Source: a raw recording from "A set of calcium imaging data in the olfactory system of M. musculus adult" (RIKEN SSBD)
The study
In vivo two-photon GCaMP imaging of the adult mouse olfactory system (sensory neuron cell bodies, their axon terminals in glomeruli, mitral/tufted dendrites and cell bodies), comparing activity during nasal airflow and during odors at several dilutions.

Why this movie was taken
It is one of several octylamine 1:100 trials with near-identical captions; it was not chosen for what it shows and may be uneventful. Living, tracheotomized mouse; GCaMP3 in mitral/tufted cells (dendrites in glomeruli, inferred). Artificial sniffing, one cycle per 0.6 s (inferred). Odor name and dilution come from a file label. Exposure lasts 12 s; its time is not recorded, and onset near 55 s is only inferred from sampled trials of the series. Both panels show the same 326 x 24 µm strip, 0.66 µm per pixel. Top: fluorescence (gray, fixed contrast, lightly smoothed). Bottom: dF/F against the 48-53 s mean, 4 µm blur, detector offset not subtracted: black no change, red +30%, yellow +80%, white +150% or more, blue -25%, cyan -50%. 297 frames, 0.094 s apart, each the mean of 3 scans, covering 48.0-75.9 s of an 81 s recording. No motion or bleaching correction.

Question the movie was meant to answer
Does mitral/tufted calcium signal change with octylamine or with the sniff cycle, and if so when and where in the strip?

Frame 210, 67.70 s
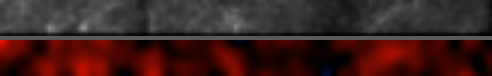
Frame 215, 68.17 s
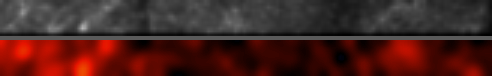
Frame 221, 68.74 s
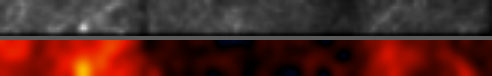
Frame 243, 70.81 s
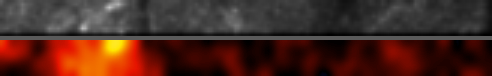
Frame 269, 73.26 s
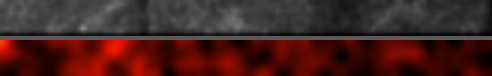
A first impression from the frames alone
Sniff-paced second episode of firing after near silence. Seen: mitral/tufted GCaMP falls to about +5-10% by 67.98 s. It then rises once per ~0.6 s cycle, builds over about four cycles to ~+70% at 70.06 s, and fades by 74.5 s. My notes record the same late course in three repeat trials. Inference: a passive offset tail should only decay, but this one collapses, rebuilds and decays again. Candidates are an off-response, recovery of adapted or spike-blocked sensory neurons as octylamine falls back through an effective concentration, odor lingering in the mucus, or airflow acting on sensitised neurons. Simple release from block does not explain why a collapse comes first.

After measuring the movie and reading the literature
Smell response stops, then returns after odor ends
In 4 of 4 trials of one odor in one field of view, part of the mouse olfactory bulb skipped a single sniff at about the time the odor is thought to end, and then responded again sniff by sniff for about six seconds; the cause is untested.

What decides the cause could not be tested: there is no odor concentration trace, valve record, blank trial, other dilution or sensory-terminal movie, and all trials come from one field of view. What follows separates what is seen from what is inferred.

Seen: in the half of the first glomerulus next to the dark border, mitral/tufted calcium falls to about +0.11, climbs once per sniff to +0.95 at 70.06 s and fades by about 74 s. It happens in 4 of 4 trials. Registration, saturation, light spread and processing do not explain it.

The movie supplies a rough clock: the middle glomerulus is released from suppression in a step at 67.2-67.3 s, about 12 s after the first deflections, which matches the stated exposure. I infer that this marks odor end. After it, in 4 of 4 trials, this half shows one sniff with no step, then 0.15-0.18, then 0.33-0.53, larger than any of the previous nine odor steps and than every clean-air step. So for this half the 'collapse' is one missed sniff on top of an already falling signal. It is not so for the far half, which shows no detectable steps over the last four or five odor sniffs and returns with 0.17-0.22 on the second sniff after odor end, at a shifted phase.

My preferred account, about 45%, is residual octylamine acting on sensory neurons whose sensitivity is recovering. It explains both halves: one stops when the odor falls, the other had all but stopped already, and both return. Against it, a sinusoid fit shows little gain over the odor period, and the middle glomerulus is not consistently suppressed again. The small rise of the right glomerulus in 4 of 4 trials fits a residue, but fits a weak second delivery pulse as well, which I put at 25%. A bulbar off-response (20%) could supply the silent sniff.

The source paper could not be read and the record says nothing of this. The nearest opened paper attributes small post-odor transients under artificial inhalation to incomplete clearance; another describes mitral/tufted OFF responses as mainly the inverse of the on-pattern. What is left is the order: a skipped sniff, a rebuild and a decay in the same odor-excited glomerulus, repeatable at one site. It is a clear case of a known kind of event. A concentration trace and blanks would come first.

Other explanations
(1) Weak second pulse or delivery gap from the olfactometer, about 25%. FOR: same timing in 4 of 4; a one-sniff gap looks like switching; the right glomerulus also rises slightly in 4 of 4. AGAINST: no consistent renewed suppression of the middle glomerulus. Only a strong pulse is disfavoured. No concentration trace.
(2) Bulb off-response (offset inhibition then release, or rebound), about 20%. FOR: mitral/tufted off-responses are published and could give the silent sniff. AGAINST: those are described mainly as the inverse of the on-pattern; here an odor-excited glomerulus returns and is paced by sniffs. Sensory terminals were not imaged.
(3) Release from sensory spike block alone, about 6%. FOR: px 5-50 goes from no detectable steps to 0.17-0.22 after offset, 4 of 4. AGAINST: it does not explain why 'near' stops first.
(4) Clean airflow on sensitised neurons, about 3%. FOR: sniff-paced. AGAINST: clean-air steps in 'near' never exceed 0.10 and the episode fades while the middle glomerulus keeps its rhythm. No sniff-off test.
(5) Motion, focus, saturation, light spread or processing, about 1%. AGAINST: checks.

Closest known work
Nearest opened: PMC6597857 (passages): artificial inhalation, two-photon imaging; small transients right after odor attributed to incomplete odor clearance. Same: inhalation-linked response after odor. Differs: small, 0.25 Hz, no reported missed inhalation then build-up.
PMC13066794 (opened, passages): mitral/tufted glomerular OFF responses lasting seconds, PID-checked offset. Same: post-odor activity in M/T dendrites. Differs: OFF population pattern inverted relative to ON; awake mice, 5 s odors.
PMC3578271 (opened, passages): OFF responses in juxtaglomerular neurons; other cell type.
PMC6045664 (opened, passages): depolarisation-induced sodium-channel inactivation in sensory neurons; mechanism only.
PMC8369031 (opened, passages): sensory adaptation with recovery in seconds; mechanism only.
PMC4585128 (opened, passages): habituation after 30 s odor reflects reduced sensory input, recovering over minutes, slower than here.
PMC3761593 (odor afterimage, known only from a reference title) and PMC3098702: not in the open collection.
Left as new, as far as read: the order one skipped sniff, rebuild, decay in the same odor-excited glomerulus, 4 of 4 trials at one site.

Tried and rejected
Motion or focus: shift across the dip at most about 0.4 px (0.26 µm), structure r 0.92-0.98. Saturation and frozen frames: none that matter in this epoch. Indicator decay alone: decay cannot rebuild the signal, and the dip survives a rough deconvolution with an assumed 0.45 s constant. Light spread: px beyond 144 do not rise. Processing: averaging 3 scans, spatial smoothing, gamma and the unsubtracted offset rescale or blur values but cannot make a dip and rebound in one region only; the gray panel shows it without the dF/F step. The excerpt ends at 75.9 s, after the fade, and omits nothing inside it. Different dendrites in the second episode: not supported for 'near', but only weakly tested. A claim in my first draft that one missed sniff applies to the whole left area was dropped after a check. Airflow pause at the missed sniff: the middle glomerulus has steps of 0.02, 0.07, 0.09, 0.07 there, against clean-air means 0.015-0.05, so a pause is not evident but is not excluded. Script error in a check, fixed in a check.

